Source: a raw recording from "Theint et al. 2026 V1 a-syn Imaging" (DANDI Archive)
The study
Lewy body dementias involve alpha-synuclein aggregates in cortical neurons and impaired visual perception. Thy1-jRGECO1a mice were injected in primary visual cortex (V1) with alpha-synuclein pre-formed fibrils, which seed aggregates, or a control solution, and imaged awake through a cranial window over the following months.

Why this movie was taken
It is one of many recordings of spontaneous or visually evoked activity, not chosen for what it shows. Awake head-fixed mouse 465, upper layers of V1, 2 months after injection; which injection is not stated. Left: fluorescence of jRGECO1a, a red calcium indicator that brightens in neurons and their processes when they fire; it does not report aggregates. Right: same field, dF/F against each pixel's 30th percentile in this clip, 0% black to +79% white; faint flickering grain is photon noise. Gratings in one of 8 directions were shown to the opposite eye for 1 s, then 3 s gray; onsets and directions are not in the file. 150 frames, 0.4 s apart (4 raw frames averaged), 0 to 59.6 s, an excerpt of a longer recording. Pixels 1.1 µm. Frames were rigidly aligned; depth motion remains and bleaching is uncorrected. Orientation may be rotated or mirrored.

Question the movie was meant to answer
Which neurons or processes in this V1 field change their calcium signal during grating presentation, when, and how strongly?

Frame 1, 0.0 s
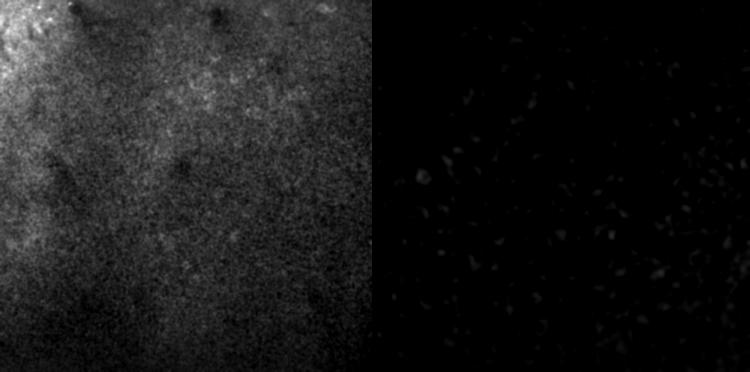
The tissue is upper-layer visual cortex of an awake mouse, where excitatory cell bodies sit in a felt of dendrites, axons and synapses (neuropil) threaded by blood vessels. When a neuron fires, calcium enters through voltage-gated channels and binds jRGECO1a, which brightens within tens of milliseconds. In V1 of anesthetized Thy1-jRGECO1a mice the signal halved 0.11 to 0.18 s after the last response peak [PMC6181368], so each 0.4 s frame blurs a burst of spikes, and a signal lasting several frames implies continued spiking. In mouse V1 generally, many neurons prefer a particular grating direction, while running and arousal also shift their firing. The gratings therefore probe which cells and processes are driven, against ongoing spontaneous activity; seeded alpha-synuclein could alter this, but neither the injection nor any aggregate can be read here.

At the start the local network is close to its own low level. Indicator fluorescence is mostly diffuse neuropil with a few faint, ring-like cell bodies, probably cytosolic indicator around a darker nucleus, and the dark patches are probably vessels absorbing light. The dF/F is almost empty: one roughly soma-sized spot is weakly raised, possibly a neuron with residual calcium, and the other specks are hard to separate from photon noise. Sparse, low-rate firing could still go undetected, and no grating response can be assigned yet.

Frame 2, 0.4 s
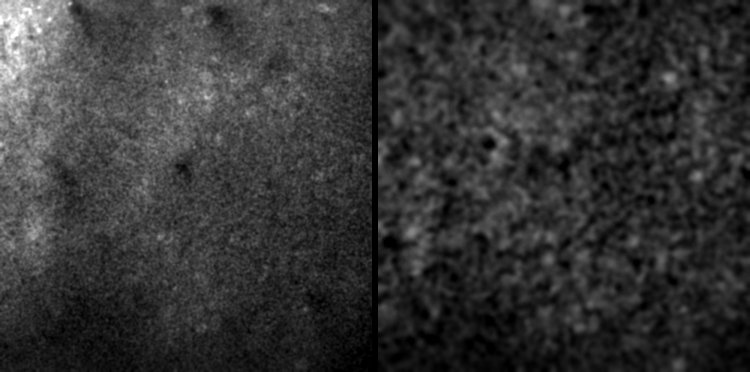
Calcium signal rises across nearly the whole network at once: mean dF/F goes from near zero to about 13% within one frame. Neuropil can brighten together when a grating or a burst of arousal drives many axons and dendrites, and jRGECO1a is fast enough to show that. In mouse V1, neuropil fluctuations that do not depend on the stimulus are coherent over at least 200 µm [PMC5519560], about half the width of this field, so a field-wide rise is plausible as activity. The central vessel stays a dark core in dF/F while the tissue around it brightens, as expected if indicator-filled processes gain calcium and the lumen does not. The vessel also looks sharper, which that contrast alone could produce, although a shift in depth could add to the rise.

A few roughly soma-sized spots stand slightly above this background and could be neurons starting to fire, but one frame cannot separate them from noise. No cause for the shared rise, grating or internal state, can be assigned.

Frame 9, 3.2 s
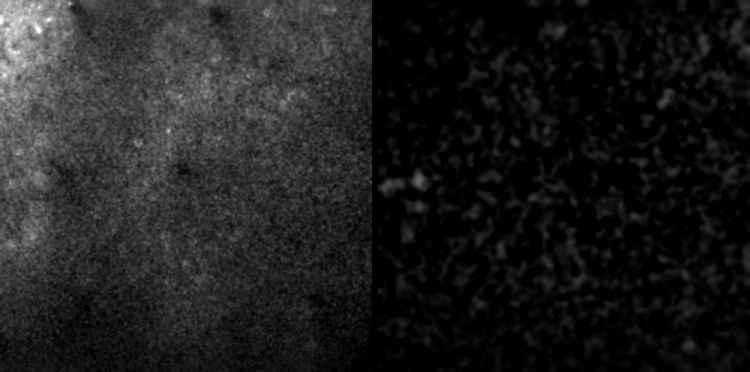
A second network-wide rise peaks at 1.2 s and then dies away over about 2 s, and one neuron fires a burst with it. Neuropil dF/F falls back at 0.8 s, returns to about 12% at 1.2 s and declines to about 2% by 3.2 s. That trailing decline is longer than the indicator's own decay, so input to the neuropil probably tapered off gradually.

The clearest active cell is a compact, soma-sized spot low on the field's edge: it brightens from 0.8 to 1.2 s, peaks around 1.6 s while the neuropil is already falling, and is almost back to baseline in dF/F by 2.4 s. The cell therefore probably kept spiking for about a second. A second spot, far across the field, stands out at 2.4 s but not at 2.8 s, so it is less certain.

At 3.2 s a small group near the first cell, farther up the same edge, is modestly raised. Its spots have changed position since 2.4 s, so different cells or processes may be active, or the tissue may be moving through focus. Without stimulus times, these transients could be grating-driven or spontaneous.

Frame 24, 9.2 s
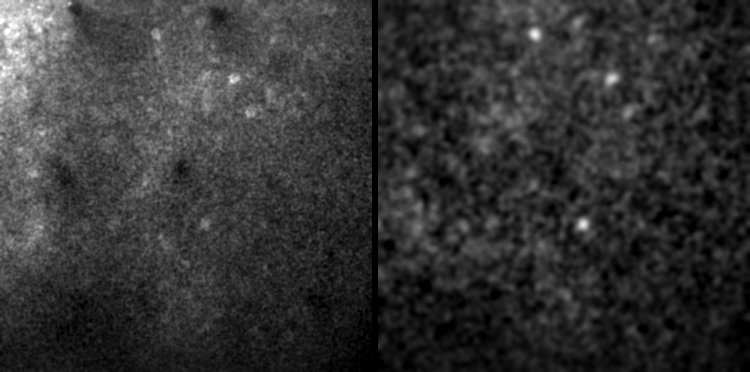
Different small sets of neurons fire brief bursts, and by 9.2 s several are active together. The lower edge cell fires again at 4.4 s and fades by 5.6 s. A different cell, a ring-shaped soma far across the field, builds up from 5.6 s, stands out strongly at 6.4 s over a nearly dark background, and is almost gone by 6.8 s. Such an isolated transient is hard to explain by whole-tissue movement, so this supports real firing. By 8.0 s several somata are raised. One of them brightens further by 9.2 s, joined by two strong, well-separated cells that were not prominent at 8.0 s. This scattered pattern fits mouse V1 generally, where neighbours often prefer different directions.

Neuropil dF/F rises at 4.0 s, 5.6 s, 7.6 to 8.0 s and 9.2 s, with low levels between. These gaps of about 1.2 to 2 s are shorter and less regular than a 4 s grating cycle, so gratings alone do not explain the rises; ongoing network activity or arousal probably contributes. The rises are also uneven, sparing the bright corner at 4.0 s, which could reflect local input or motion.

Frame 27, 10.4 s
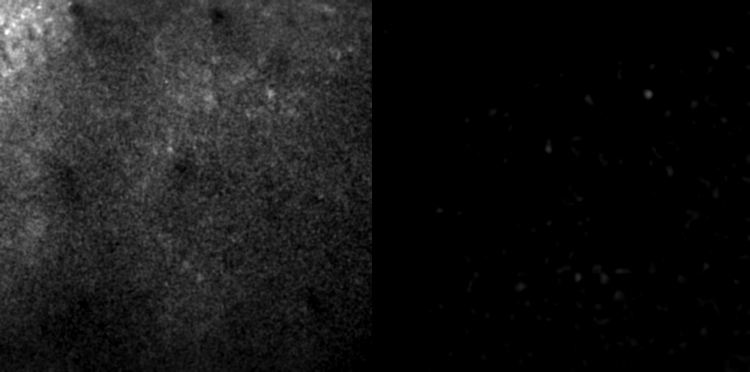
The burst of firing at 9.2 s ends quickly, and no comparably strong one replaces it. The two strong cells nearer the top of the field lose almost all their dF/F by 9.6 s. The third stays weakly raised until about 10.0 s and is gone by 10.4 s, as if it fired a little longer. In Thy1-jRGECO1a mice the signal can halve within 0.11 to 0.18 s [PMC6181368], so near-complete loss in one 0.4 s frame fits neurons that simply stop spiking.

Neuropil dF/F falls from 9.2 to 9.6 s and then, at 10.4 s, drops to near zero across almost the whole field. Shared input ending could do this, and the drop is fast but not too fast for the indicator. Dark, soma-sized gaps sharpen somewhat in the bright corner at the same time. That could mean less neuropil haze over them or a small shift in depth, and this frame cannot separate the two. A few weak spots remain, one matching a brightened soma that may be firing.

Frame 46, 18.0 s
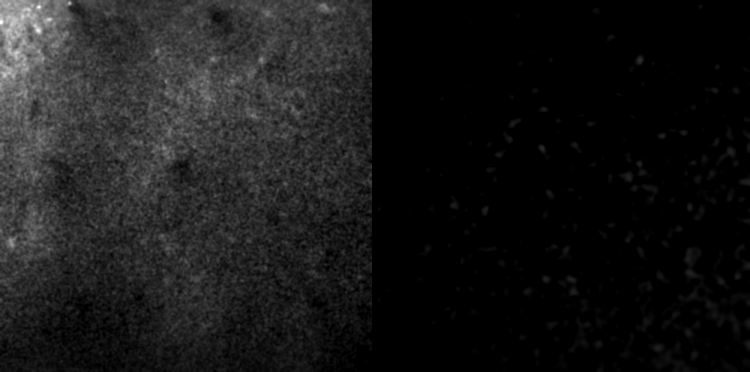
The network has one main shared episode in this stretch, at 13.2 to 14.0 s, and is otherwise close to silent with single neurons firing. Neuropil dF/F stays near zero from 10.8 to 12.8 s, climbs to 7 to 9% at 13.2 to 14.0 s, more in the upper field than the lower, and collapses by 14.4 s. Three raised frames in a row suggest about a second of shared drive, from a grating or arousal. At 15.6 s it flickers to about 4% for one frame only.

A soma at the upper edge starts to brighten at 12.8 s, just before the shared rise, peaks at 13.2 s and is gone by 14.4 s, so it probably fired for about a second. A different, isolated cell lower in the field is modestly raised at 14.4 s and peaks at 14.8 s against a quiet background, fading by 15.6 s. The lower edge cell, silent since about 5.6 s, gives a modest transient at 17.2 to 17.6 s and is back near rest by 18.0 s. With so little neuropil signal around them, these cells probably fire on sparse or private input.

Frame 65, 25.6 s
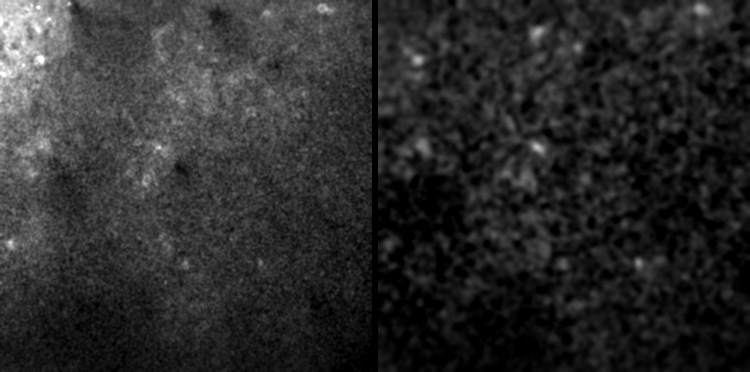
Two volleys of activity, at 20.0 to 20.4 s and at 25.2 to 25.6 s, bracket a period when a few neurons fire largely on their own. At 20.4 s a soma at the edge of the bright corner reaches the top of the dF/F scale and a second, between the vessels, brightens with the neuropil around it; both have faded by 21.6 s. The lower edge cell, the one that fired at 1.6 s, then gives its longest bout so far. It rises at 22.4 s, is at the ceiling at 22.8 and 23.2 s, still strong at 24.0 s and weak by 24.4 s, so spiking probably continued for over a second and a half. A soma at the opposite edge is strong only at 22.4 to 22.8 s.

At 24.4 s the neuropil is nearly silent, yet several somata stay raised, including the ring-shaped upper-edge cell that fired at 12.8 to 13.6 s and is now active from 23.2 to 25.6 s. That favours real firing over a field-wide focus shift.

At 25.2 s a soma inside the bright corner reaches the ceiling as neuropil rises most strongly in the upper field, and it is already weaker at 25.6 s. Smaller neuropil rises at 22.0 and 22.8 s leave no regular spacing, so visual drive, arousal or motion could each contribute.

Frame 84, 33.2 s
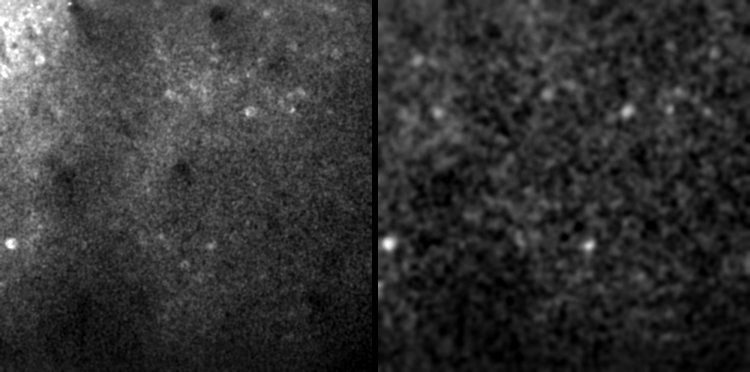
Individual neurons keep firing brief bursts, several at the same places as before, and the stretch ends in the longest network-wide volley so far. At 26.4 s a ring-shaped soma in the upper middle brightens strongly while neuropil nearby stays low; a second, about 55 µm away, rises behind it, reaching its own peak at 27.2 s as the first is fading. Both are gone by 28.0 s, when almost the whole field is silent. The offset of about half a second suggests overlapping rather than identical input. The first is weakly raised again at 32.0 s and the second strongly at 32.8 s.

The upper-edge cell active earlier brightens at 29.6 s, and the inner bright-corner cell of 25.2 s returns at 29.2 s and from 30.4 to 31.2 s. The lower edge cell is strong at 29.2 to 29.6 s, nearly invisible at 30.8 s, and strong again at 33.2 s. Its soma at 30.8 s is dimmer than at the quiet 28.0 s, so slow focus drift or a change in resting calcium may add to its firing-related changes.

Neuropil rises at 29.2 s and then stays at 10 to 14% from 32.0 to 33.2 s, while a bright-corner edge cell and the inner corner cell reach the ceiling in turn, at 32.4 and 32.8 s. A plateau longer than 1 s suits arousal at least as well as a single grating.

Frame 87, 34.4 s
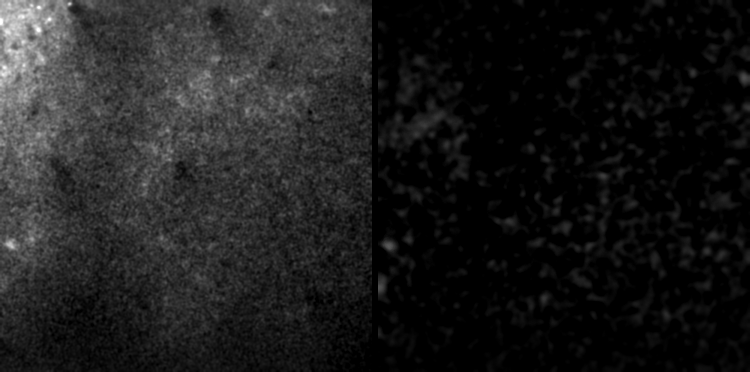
The volley at 33.2 s breaks up within a second, and firing shrinks to two cells before the network falls quiet. By 33.6 s most raised somata have lost their dF/F, but a ring-shaped soma in the upper middle, only weakly raised at 33.2 s, now stands out sharply. It keeps a faint remnant at 34.0 s and is gone by 34.4 s, which fits a short spike burst followed by calcium clearance. The lower edge cell stays strong through 33.6 s, is weaker but still clearly raised at 34.0 s and near background by 34.4 s, so it probably fired for about a second.

Neuropil dF/F is still about 11% at 33.6 s, then drops to under 2% by 34.4 s. Shared input fading would explain this, and the indicator is fast enough to follow it. Dark soma-sized gaps sharpen in the bright corner meanwhile, which fits either less neuropil haze over them or a small depth shift, so the near-silence may overstate the fall in firing.

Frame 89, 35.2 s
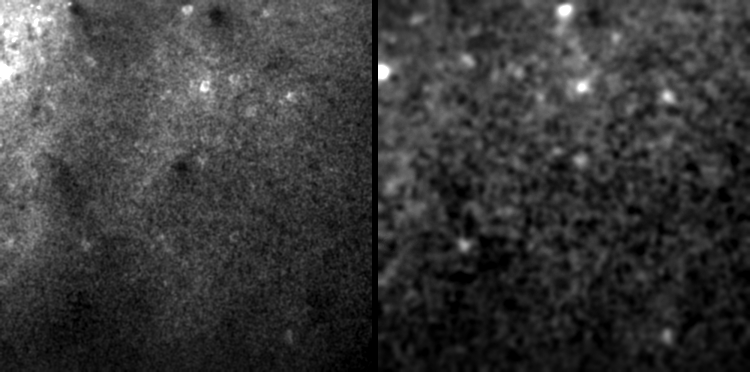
The network leaves its near-silence abruptly, with a scattered set of neurons probably firing together by 35.2 s, although a return of focus likely adds to the change. At 34.8 s most of the field is still quiet and only one small spot near the edge, between the bright corner and the lower edge cell, stands out. It largely sinks into the background by 35.2 s, so it could be a brief burst or a focus effect.

Within that frame, a bright-corner edge cell, an upper-edge soma beside a vessel and an upper-middle soma become strongly raised, with weaker cells across the field. Such uneven rises above the neuropil favour calcium entry during spiking. Yet several ring-shaped somata replace diffuse fluorescence, the corner's dark gaps blur and the lower edge cell dims, supporting the depth shift suspected at 34.4 s. The neuropil rise, about 2 s after the 33.2 s volley, fits a strict 4 s rhythm poorly.

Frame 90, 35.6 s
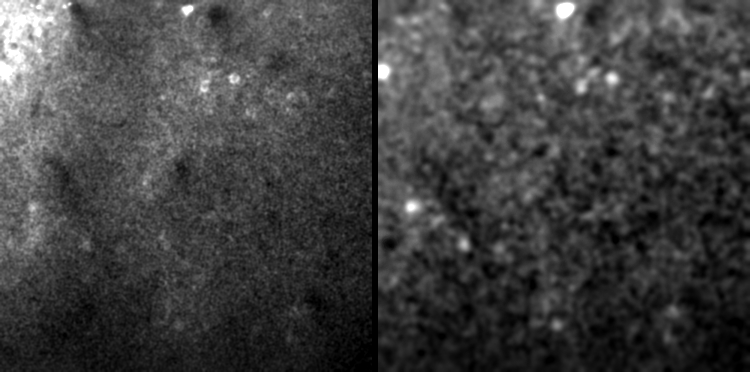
Firing persists in some neurons of the volley and passes to others, so the activity looks staggered rather than a single synchronized burst. The upper-edge soma beside the vessel grows brighter and fuller, probably because further spikes add calcium faster than the cell clears it. The bright-corner edge cell stays strongly raised. In the upper middle, the ring-shaped soma that also fired at 26.8 s loses some of its dF/F just as a neighbour about 35 µm away rises sharply. That neighbour is not its partner of 26.8 s, which stays quiet here, but the soma that was active at 8.0 and 9.2 s. The first cell thus fires alongside different neighbours at different times, as expected if each receives its own mix of inputs.

A soma below the bright corner, near the left vessel, also becomes strongly raised, while cells farther across the field fade. Neuropil climbs slightly further, to about 18%, so these opposite changes favour cell-specific firing over one field-wide signal. A dark patch in the lower field, probably a vessel, stands out more as the surrounding neuropil brightens; a small depth shift may also alter some amplitudes.

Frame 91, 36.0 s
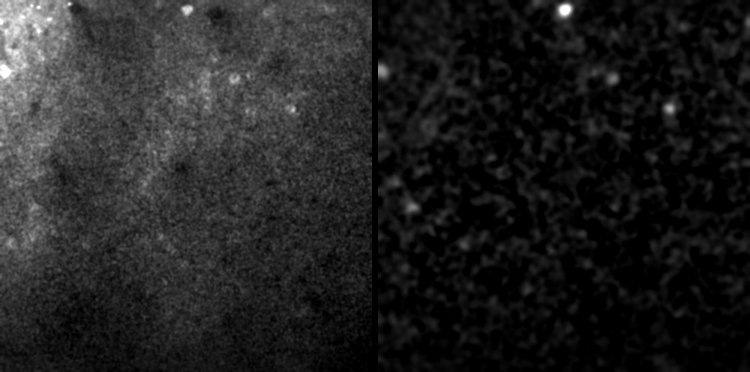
The volley collapses within one frame to a few cells, probably because shared input ends. Neuropil dF/F falls from about 18% to under 4%, while dark soma-sized gaps sharpen again in the bright corner, the same combination as at 10.4 and 34.4 s. Less neuropil haze over the gaps would do this, though a shift in focus could exaggerate the drop.

The cells do not fade equally. The upper-edge soma beside the vessel stays strongly raised against its surroundings, though dimmer in fluorescence. Because the indicator decays in a fraction of a frame, the cell probably went on spiking after the others stopped. The bright-corner edge cell, the cell near the left vessel and the upper-middle soma that rose at 35.6 s keep weaker remnants, as expected if their spiking has just ended.

One compact soma farther across the upper field brightens against the falling background. It could be newly firing, but it lies slightly off a faint ring seen at 35.6 s, so a neighbouring cell coming into focus is also possible.

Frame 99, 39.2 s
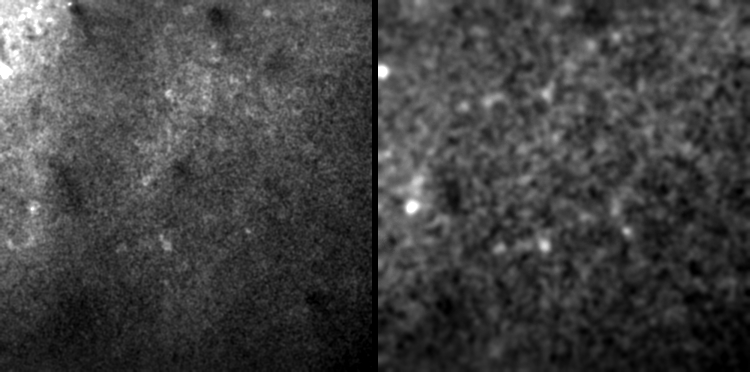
The network falls almost silent and then recruits a partly different set of neurons. The remnants of the last volley clear first: the upper-edge soma beside the vessel is faint at 36.4 s and nearly gone by 37.2 s, as expected once spiking stops and calcium is removed.

Neuropil dF/F climbs from about 1% at 37.2 s to 5% at 37.6 s and 10% at 38.8 s, then jumps to about 19% at 39.2 s, the highest level so far. A lower-middle soma is already raised at 38.4 s and brightens further. The bright-corner edge cell and a soma near the left vessel become strongly raised by 39.2 s, while the upper-edge soma brightens only modestly, hardly more than its surroundings. This selectivity favours new spiking by particular cells, two of them probably active at 35.6 s as well.

The slow neuropil climb suits growing arousal better than a single grating onset, although the final jump could be visual drive. The central vessel blurs at 39.2 s, so depth motion may inflate the rise.

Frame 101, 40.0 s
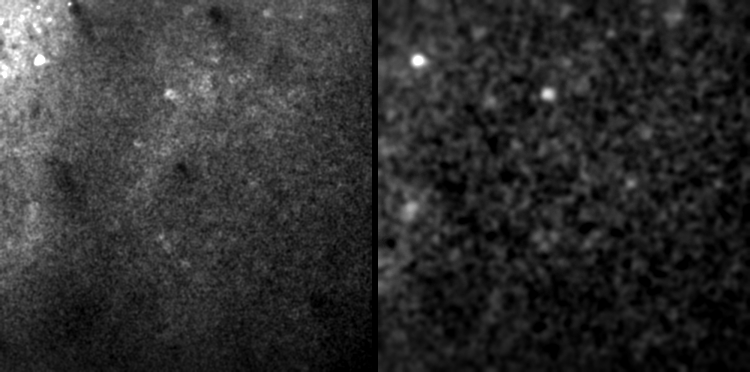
Activity passes from one small set of neurons to another, and two cells stay strongly active as the network quiets. By 39.6 s the bright-corner edge cell has lost much of its lead over the surrounding tissue, and it has none by 40.0 s, while a different soma, further inside that corner, and an upper-middle soma rise sharply at 39.6 s. The upper-middle soma was already weakly raised in the same place at 39.2 s, so sideways movement of the tissue cannot explain the switch in the corner. Both cells probably fired spike bursts: at 40.0 s the corner cell is still very strong and the upper-middle one is weaker, as expected if its spiking is ending. The soma near the left vessel is still at the ceiling at 39.6 s and fades to a diffuse remnant by 40.0 s, and the lower-middle soma sinks toward background.

Neuropil dF/F holds at about 19% through 39.6 s overall, already lower in the lower field, and halves by 40.0 s. Shared input may be ending; a small depth shift could add to the drop and affect which somata are seen.

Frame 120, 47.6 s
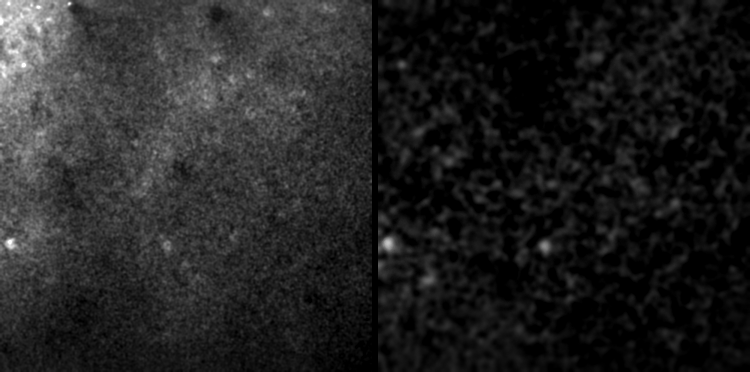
The lower edge cell keeps firing in separate bouts while other neurons take brief turns. Its dF/F is raised at 41.2 to 41.6 s, weak at 42.4 s, up again at 42.8 s, near background by 44.0 s, strong from 45.2 to 46.0 s, weak at 46.8 s and raised again at 47.2 to 47.6 s. At that last point the neuropil is almost silent and a lower-middle soma stands out with it, so spike bursts in these two cells explain the signal better than a field-wide shift does.

Between those bouts, at 44.4 to 44.8 s, two upper-middle somata become strongly raised together: the one that peaked at 27.2 s reaches the ceiling, and the ring-shaped one that stood out at 33.6 s joins it. They are quiet again by 45.2 s, when the upper-edge ring cell, active earlier at 12.8, 23.6 and 29.6 s, rises to the ceiling and stays there until 46.0 s. Its second-long signal implies continued spiking.

The earlier pair winds down: the upper-middle soma is gone by 41.2 s, while the inner corner cell flares again at 41.2 s and fades to a trace at 42.4 s. Neuropil rises for one frame at 41.2 s and more lastingly from 44.0 to 46.0 s, with low levels around 42.0 and 47.6 s. Visual drive and arousal both remain possible causes.

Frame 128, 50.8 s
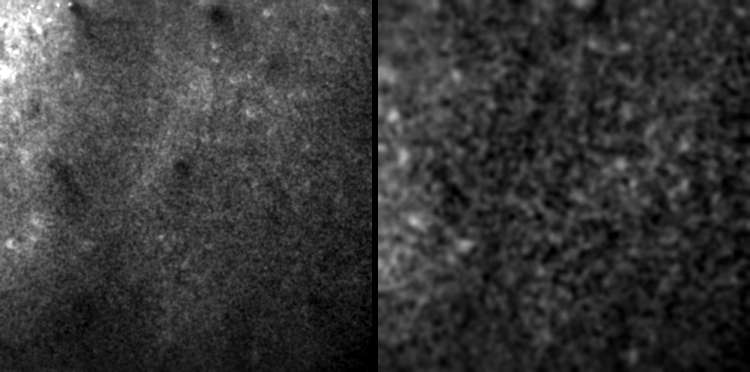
The lower edge cell fires another strong bout while the surrounding network stays active for about two seconds. By 48.0 s this cell and the lower-middle soma have lost most of their dF/F even as neuropil rises, so field-wide dimming cannot explain the loss. At 49.2 s the edge cell reaches the top of the dF/F scale together with a soma at the edge of the bright corner, above the corner edge cell seen earlier. The corner soma is much weaker by 49.6 s, while the edge cell stays at the ceiling to 50.0 s and is fading but still raised at 50.4 s, so it probably spiked for over a second.

By 50.8 s several soma-sized spots along the same side, near the left vessel and below the corner, stand modestly above raised local neuropil, probably from shared local input or an uneven focus shift; one frame cannot show which.

Neuropil rises at 48.0 s and stays at 11 to 14% from 48.8 to 50.8 s. That outlasts a 1 s grating and spans most of a stimulus cycle, so arousal or another sustained input probably contributes.

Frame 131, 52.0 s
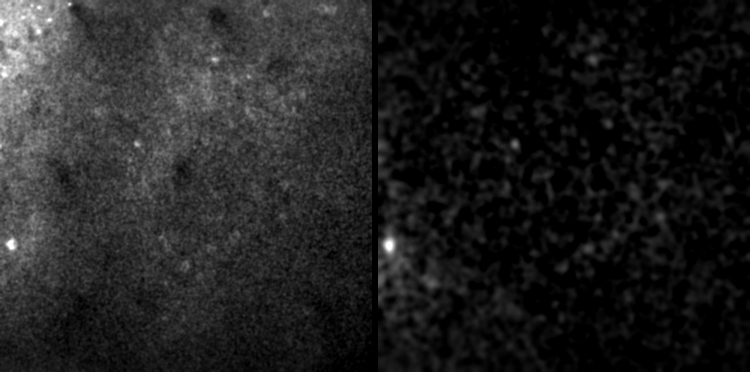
The lower edge cell fires another strong bout just as the rest of the network falls nearly silent. Its dF/F is near background at 51.2 and 51.6 s, then reaches the top of the scale by 52.0 s while its soma brightens by about half in fluorescence, as expected from a rapid spike burst. No other soma brightens comparably in that frame and the field as a whole is dimming, so a focus shift or a field-wide change is unlikely to explain the jump. One compact spot between the two vessels stays modestly raised from 51.6 to 52.0 s, close to where a soma fired at 20.4 s, so it is probably the same cell or a process of it.

Neuropil dF/F falls stepwise from about 14% at 50.8 s to 3% at 52.0 s, which suggests shared input ending in stages. The edge cell's burst during this fall shows that its firing is not tied to the shared signal.

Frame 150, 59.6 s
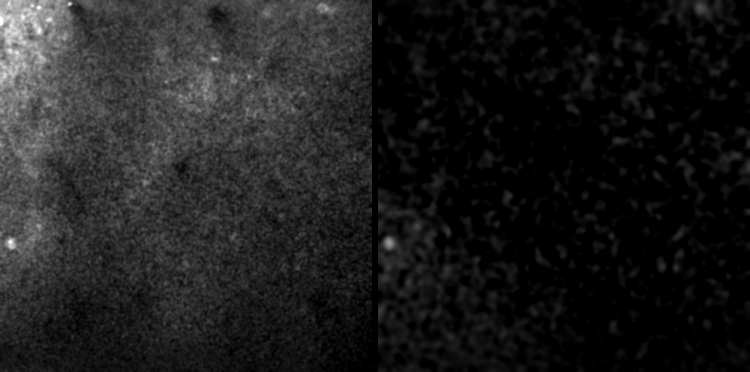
The lower edge cell fires in repeated bouts to the end, while other neurons take brief turns around it. Its dF/F falls by 53.2 s, flares at 53.6 s, is near background at 54.4 s, strong at 56.0 s, low at 57.2 s, at the top of the scale at 58.0 to 58.4 s and modest at 59.6 s, as expected for separate spike bursts followed by calcium clearance. A soma across the field is weakly raised around the same times, at 55.6 to 56.0 and at 58.4 s, which could mean shared input. Separately, the ring-shaped soma that fired at 6.4 s, near the far upper edge, is strong only at 54.4 s. At 57.2 s a soma below the upper vessel, not the upper-edge cell of the 35.6 s volley, stands out and then fades.

Neuropil rises at 53.2 s, 55.2 to 56.0 s and 57.2 to 58.0 s, about 2 s apart. The edge cell is at rest as neuropil rises at 57.2 s and brightest as it falls at 58.4 s, so the two signals are separable. Without onset times, grating responses remain unassigned.

